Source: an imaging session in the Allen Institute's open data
# When the mouse stops, its visual cortex often drops into a 4 Hz idle and keeps the picture

About a second and a half after this mouse stopped licking or shifting its feet, its primary visual cortex often went quiet. Nothing had changed on the screen. Yet most neurons lowered their activity together, stayed low for about two seconds, and then came back. There were 78 such lulls in a quarter of an hour. During them the deepest cells imaged, especially the large ones, pulsed in unison a little over four times a second.

The lulls look like gaps in vision, but the image survived them. The remaining activity still identified the stripes on the screen, and a new picture brought the cortex back at once. The same cells held a second surprise. They were so sensitive to where the stripes lay that a single vertical grating could evoke a whole ring of different activity patterns, most likely because the eye was moving.

## The circuit and the experiment

Primary visual cortex receives the retinal image through the thalamus, mainly in layer 4, and passes it to layers 2/3 above and layer 5 below. Many of its neurons respond to edges of one orientation. Those called simple cells also need the light and dark sides of the edge to fall in particular places. Cortex and thalamus form a loop whose behaviour changes with movement and arousal, so the same image can meet a very different circuit from one second to the next.

The mouse was a three-month-old male whose neurons, excitatory and inhibitory alike, were targeted with a fast calcium indicator tethered to ribosomes in the cell body (jGCaMP8s). Eight planes, 400 µm wide and 40 to 320 µm deep, were each imaged 9.5 times a second and yielded 2,857 neurons. Activity is given as the percentage change from a cell's baseline fluorescence (ΔF/F).

This was the first stage of training in a change-detection task. A stationary grating stayed on the screen for 5 to 11 seconds and was then replaced by one at right angles to it. Each of the 119 changes brought a free drop of water 0.13 seconds later. There were two vertical and two horizontal gratings. The members of each pair, called A and B here, were rotated 180° from each other, which keeps the orientation and, judging by the responses, swaps the light and dark bars.

The cortex responded within a tenth of a second of a change. The mouse licked within a second on 65% of changes, against 25% expected by chance, though it may have been responding to the water. It ran only 11% of the time. Mostly it drank, fidgeted briefly and sat still, so the session contains a long series of small stops.

## 1. Nearly the whole population falls quiet together

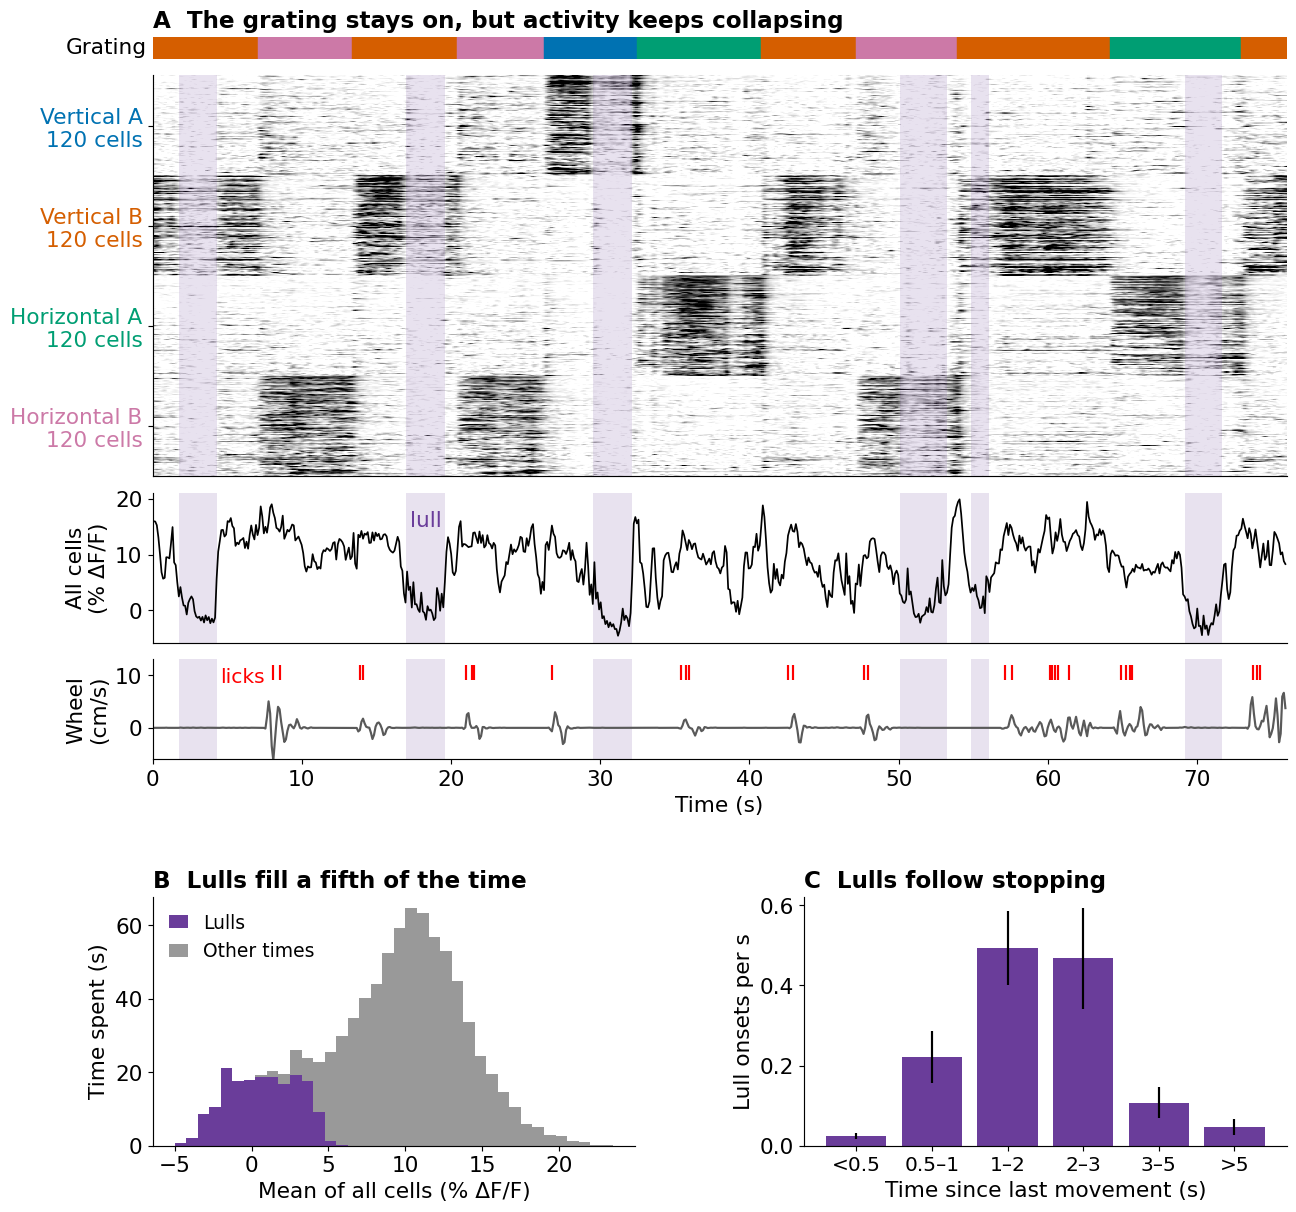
Each grating recruited its own group of cells, and the purple bands in panel A show those groups fading in mid-stimulus. A lull here means at least one second during which the population average stayed below 4.5% ΔF/F, about half its usual level. Lulls lasted a median of 2.3 seconds, and the longest lasted 6.9. They filled 20% of the time, or 15 to 24% with stricter or looser thresholds. They form a broad low shoulder on the distribution of activity, without a clean gap from the active state (panel B). Another 58 dips were too brief to count.

Average activity was 0.4% in lulls, against 9.7% when the mouse was equally still but the cortex was active. Spiking activity inferred from the calcium signal fell to about a third. Compared with still periods under the same grating, 89% of neurons were significantly reduced, where randomly timed episodes gave 2%. Every depth took part, and the upper and lower planes rose and fell together with a correlation of 0.87.

The drop was nearly three times larger in cell bodies than in the surrounding tissue, so it was not background glow. Nor did it build up as fatigue would: lulls took 17%, 25% and 18% of the successive thirds of the session. A decline shared by cells of every preference and depth suggests that a common source of drive is withdrawn, or that widespread inhibition is added.

## 2. Lulls follow stopping

Lulls occupied under 1% of running time. During a lick or wheel movement and the half second after it, they began at a rate of 0.025 per second. One to three seconds after the movement, the rate was 0.48 per second, about twenty times higher. After more than five seconds of stillness it was back down to 0.05 (panel C above). The median delay from the last movement was 1.4 seconds.

Long stillness did not restore steady activity, however. Counting dips of any length, the population still sank 0.27 times per second, against 0.04 during movement and 0.68 soon after a stop. But these late dips typically lasted 0.4 seconds rather than two.

Because the mouse moved after most rewards, the link to stopping could have been a fixed delay from the grating change in disguise. However, 71% of lulls began 0.5 to 3 seconds after a movement, against 30% of moments at the same delay in randomly chosen trials. Nine stops in ten closely followed licking, so the end of drinking may also matter.

Recovery needed no obvious action. Of 51 lulls that ended well away from a grating change, only a quarter ended with a lick or wheel movement. In these spontaneous recoveries the population made most of its climb in about a quarter of a second.

Stillness therefore seems to permit the quiet state, and a recent stop to make it likelier and longer. A plausible mechanism is that movement-related excitation of the thalamus and cortex falls away abruptly and the loop undershoots. That is a guess, since neither thalamic activity nor pupil size was available.

## 3. The quiet contains a beat, strongest in large deep cells

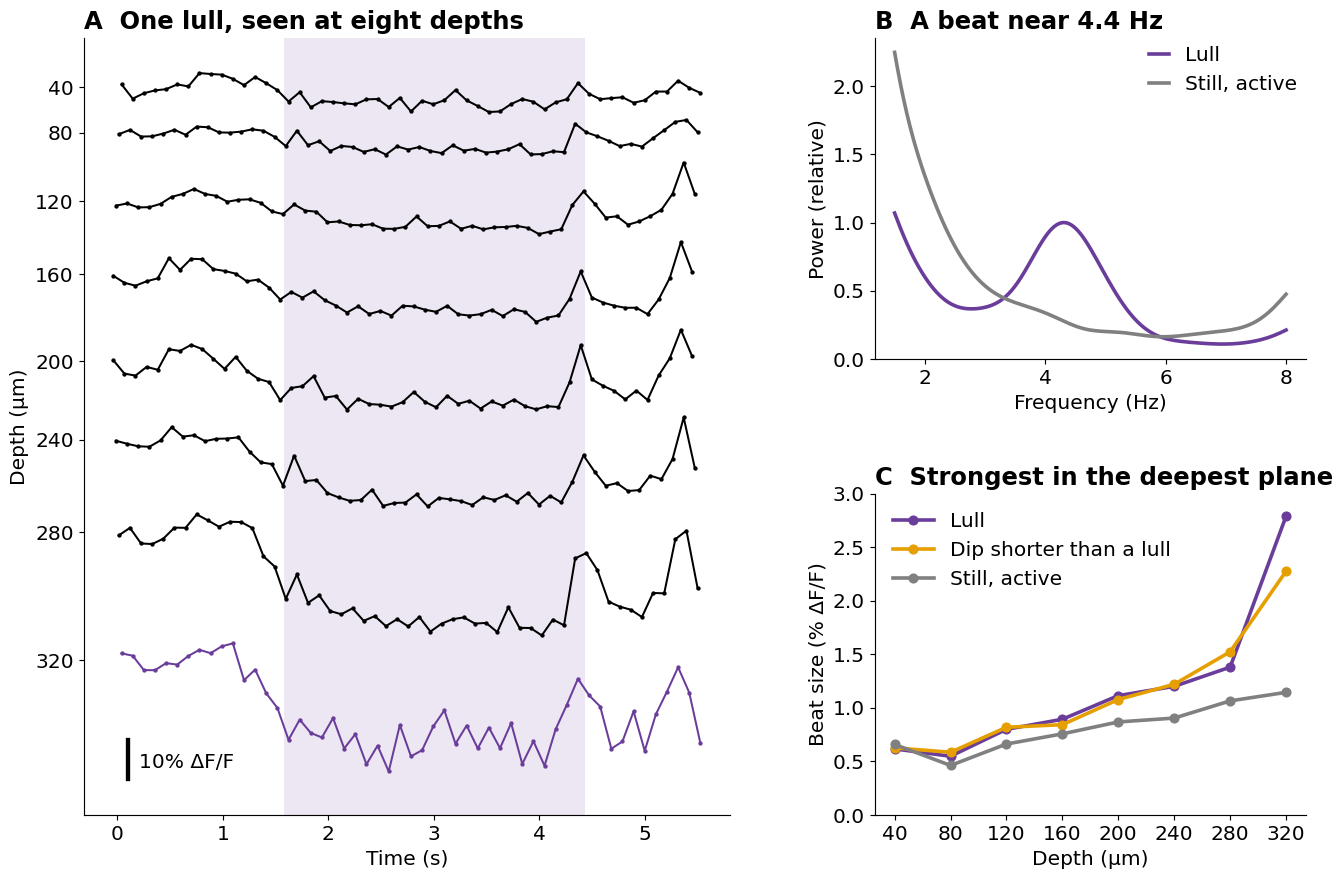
Lulls were defined only by low activity, yet 70% of them also contained a fast fluctuation stronger than nearly any seen while the mouse was still and the cortex active. Its median frequency was 4.4 Hz, and the middle half of episodes lay between 4.1 and 4.7 Hz. This is close to the fastest rhythm one plane can follow, but the planes were scanned in staggered order and together resolve it.

The beat depended sharply on depth. Between 80 and 280 µm, power in this band was about 1.5 times as high in lulls as in still, active periods. At 320 µm it was six times as high. There, about half the cells followed the shared beat closely (a correlation above 0.3), compared with 4% in the planes above. The brief dips fluctuated almost as strongly (panel C), so they are probably short bouts of the same state.

Within that deepest plane, the largest cells pulsed about 1.7 times as strongly as the smallest. The twelve most faithful followers in the whole recording all lay there, with cell bodies about 20 µm across against the plane's median of 15. Large, widely spaced cell bodies beneath a dense sheet of small ones suggest the top of layer 5. The nominal depth is shallow for that layer, so the assignment is tentative.

Breathing or brain movement could also produce a rhythm, but they fit poorly. Movement should brighten some cells and dim others. Instead, 93% of the deepest cells pulsed significantly in step and none in opposition. The 40 µm plane, scanned at the same instant, showed no extra beat at all. And from 280 to 320 µm the beat grew by 63% in cell bodies but only 11% in the tissue around them.

Electrical recordings in awake mice have described a 3–5 Hz rhythm in visual cortex, often evoked by visual stimuli, that reduces neuronal responsiveness (Einstein and colleagues, 2017). It has been tied to the loop with the thalamus and likened to the human alpha rhythm (Nestvogel and McCormick, 2022). The lulls are probably that state, with brief volleys of firing separated by silences that pull the average down. Familiar images can also evoke a 5 Hz oscillation locked to their onset (Gao and colleagues, 2021). Familiarity is an unlikely cause here. Lulls began a median of 3.6 seconds into a grating, and the first one, beat included, came during the session's very first grating, before any water.

## 4. The picture persists, inside lulls as well as outside

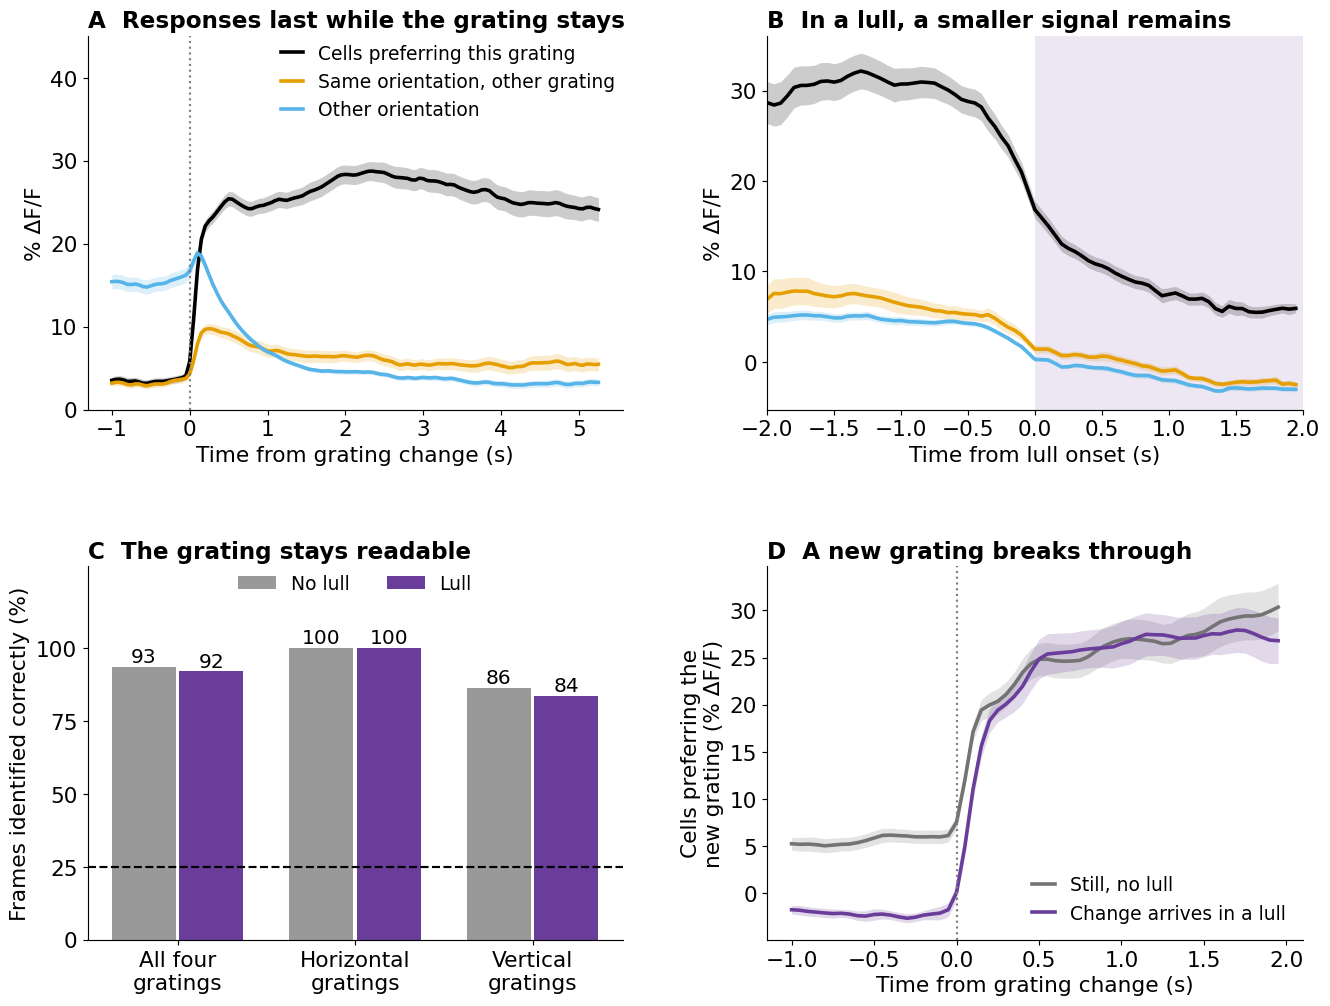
A stationary pattern might be expected to fade from the cortex within a second or so. Here it faded only partly. Between one and five seconds after a change, 84% of neurons distinguished among the four gratings, and about 80% or more did so at every depth. On trials not used to assign their preferences, tuned cells averaged 24% ΔF/F in the first second of their favourite grating and 25% in the fifth (panel A). The slow calcium signal hides an opening burst, however. Inferred spiking in the fifth second was about half that in the first, or 70% with lulls left out.

These cells cared about much more than orientation. They averaged 26% for their favourite grating, 6% for its partner of the same orientation, and 4% for gratings at right angles. The wrong bar position was nearly as ineffective as the wrong orientation. This is how simple cells behave, although sensitivity to local brightness could contribute.

A lull shrank this signal without erasing it. The gap between cells that preferred the current grating and the other tuned cells fell from about 25 percentage points to 10 (panel B). It was still 9 points more than a second into the lull, and a similar share survived in inferred spiking, so lingering calcium is an unlikely explanation.

A readout trained only on active periods, and tested on other trials, named the grating from a single imaging frame 93% of the time outside lulls and 92% of the time inside them (panel C, where the dashed line is chance). With thousands of cells such a readout can tolerate a large loss, so the signal was sufficient rather than undiminished. Still, the eye must have been open and the same cells must have been leading.

The beat itself carried the picture. At 240 µm, a cell pulsed twice as strongly when its favourite grating was on the screen as when another was, and at 320 µm about 1.6 times as strongly. This also argues against a mechanical artefact. The likely arrangement is that visual input continues to decide which cells fire, while the rhythm restricts when they can.

## 5. A new grating breaks through

If lulls disconnected the cortex, changes arriving during one should be registered poorly. Twenty-three changes arrived in a lull, and in 21 of them the population was back above the lull threshold within half a second. The rise began in the first tenth of a second, before the water came, so the image itself started the recovery.

Cells preferring the new grating began from a lower level but reached 20% ΔF/F over the first 0.6 seconds, against 22% when the change came during ordinary stillness (panel D above). The difference was not significant. The mouse's first lick came after a median of 0.67 seconds in the first case and 0.73 in the second.

This goes against a strong reading of the rhythm as a sensory gate. In lulls the response to an unchanging image was about 60% weaker, yet a new image broke through, probably because its volley of input pulls the loop out of its oscillation. The test was an easy one, however: the change was large, the water came regardless, and a lick delay of up to about 0.3 seconds could have gone undetected. A faint change might fare worse.

## 6. Vertical gratings produce a ring of patterns

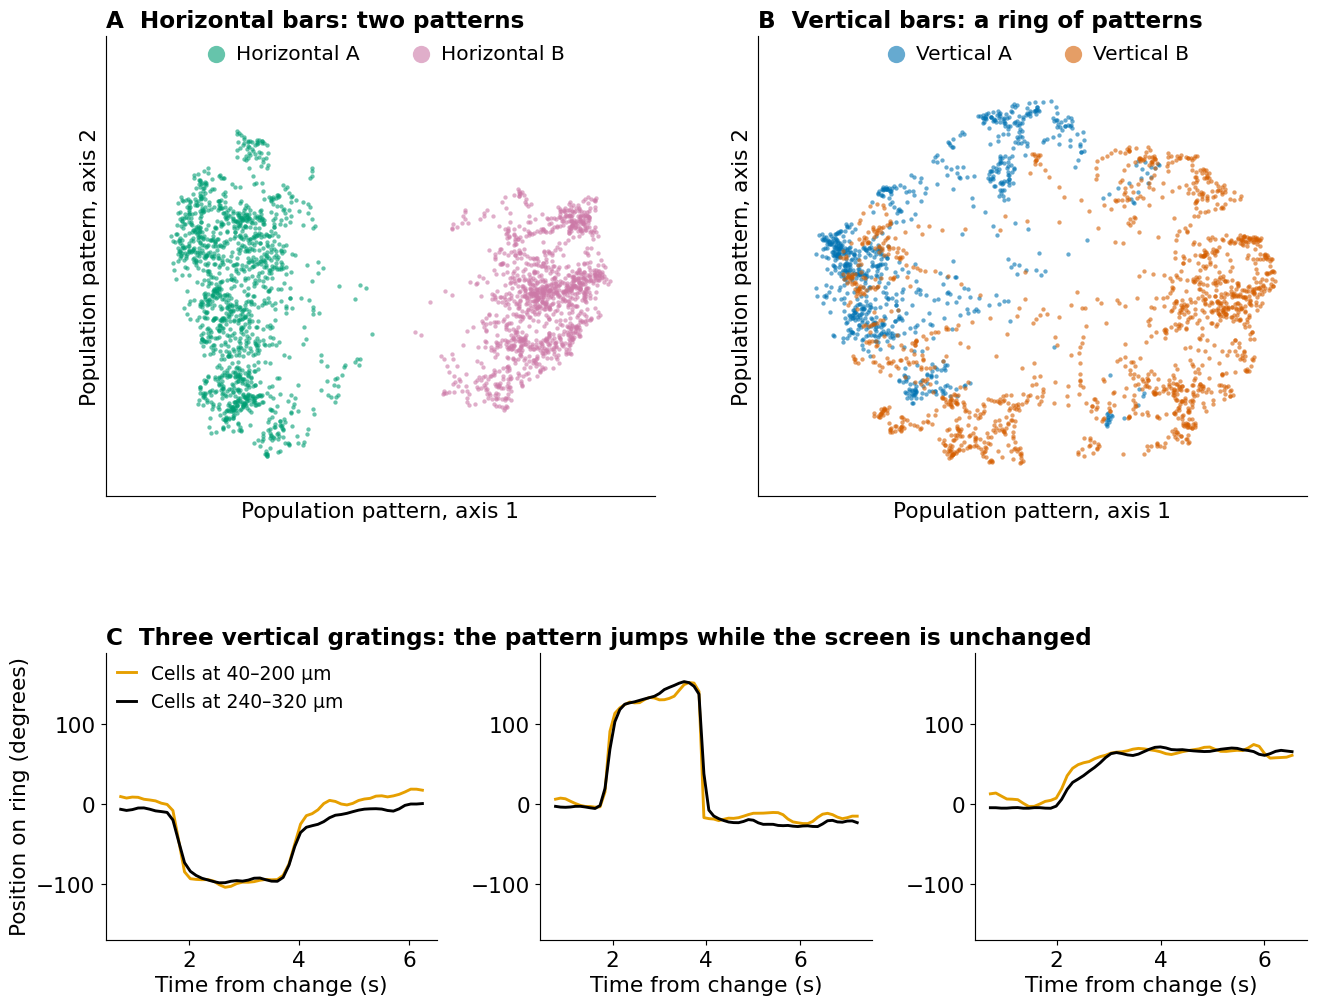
In the upper panels each dot is the population's activity at one moment outside lulls, placed so that similar patterns lie close together. The two horizontal gratings produced two separate clouds and were never confused by the readout. The two vertical gratings produced a continuous, hollow ring. Their average positions were nearly opposite, 170° apart, but the same grating could land almost anywhere on the circle. Accordingly, 84% of cells preferring horizontal bars reliably told A from B, against only 51% of cells preferring vertical bars.

The wandering was shared across the circuit. Upper and lower planes, examined separately, agreed on the position around the ring to a median of 5°, where sharing only the same grating would give about 63°. For deep cells that preferred vertical bars, the ring position read from the upper planes predicted 30% of their moment-to-moment variation. Knowing which vertical grating was actually on the screen predicted under 10%.

The pattern typically held nearly steady for seconds and then jumped (panel C). There were 25 jumps in 206 seconds of usable viewing, with a median size of 67° around the ring. Between jumps it crept at about 2° per second, in the same direction in 43 of 53 stretches, and 18 of the 25 jumps went the other way. Judged by a common criterion, large abrupt switches of pattern occurred 13 times with vertical bars and twice with horizontal bars, despite less vertical viewing time.

Eye movement is the natural explanation. In head-fixed mice, rapid eye movements are largely confined to the horizontal axis (Zahler and colleagues, 2021). A sideways shift slides vertical bars across each receptive field and hands activity to a different set of simple cells. A shift of one full stripe cycle restores the original image, which closes the ring. The same shift leaves horizontal bars unchanged. Movement of the brain, or a general change in arousal, should not spare one orientation.

This remains an inference, because no eye positions were available. One expected sign was also missing: jumps coincided with licks or wheel movements no more than chance (76% against 69%). If the inference is right, much of what looks like unreliable firing in these cells is an accurate report of a shifted retinal image.

The ring also gives a finer test of what survives a lull. Across 22 lulls, the population came back a median of 6° from where it had left off, compared with 11° over a similar interval without a lull. Lulls did not reshuffle the active cells, and they were probably not caused by shifts of gaze.

## 7. Running, and the cells that go their own way

Average activity was twice as high during running as during stillness, 11.7% against 5.7%, and licking or fidgeting brought nearly the running level, 11%. Leaving out lulls, by definition the lowest stretches, raised the still value to 8.9% and halved the gap. With lulls excluded and the grating and time in the session accounted for, running significantly raised 15% of neurons and lowered 6%, against about 1% or less by chance. About 30% were raised in the deepest plane, and also among the 50 cells of the shallowest. Running was slow, infrequent and mostly early in the session, so these fractions are rough.

Twenty-one cells, scattered across depths, followed running especially closely. Twenty of them also fell in lulls, as though running, stillness and lull were three steps on one scale. But one of the strongest running cells, at 320 µm, broke that order. It reached 45% ΔF/F during running, sank to −5% in ordinary stillness and rose again to 2% in lulls, perhaps because it receives both movement-related and rhythmic input.

Cells that favoured lulls were very rare. Only 13 of 2,857 rose significantly, few enough that some may be chance. The clearest, also at 320 µm, ran the usual scale backwards: 0% during running, 6% in stillness and 11% in lulls, when it followed the beat closely. Its type is unknown. No sizeable group of cells switched on as the others switched off. That weighs against steady local inhibition as the cause of lulls, although brief inhibitory bursts on each cycle could easily be missed by calcium imaging.

## What this session adds

In this one mouse, the visual cortex moved between an active and a quiet condition during stillness, and the quiet one was commonest and longest in the seconds just after a movement ended. It lowered activity at every depth and synchronised the large deep cells, while leaving intact which cells stood for the image. Whether the thalamus sets the beat, and whether lulls shrink once the mouse must detect changes to earn its water, are questions these fifteen minutes cannot answer.

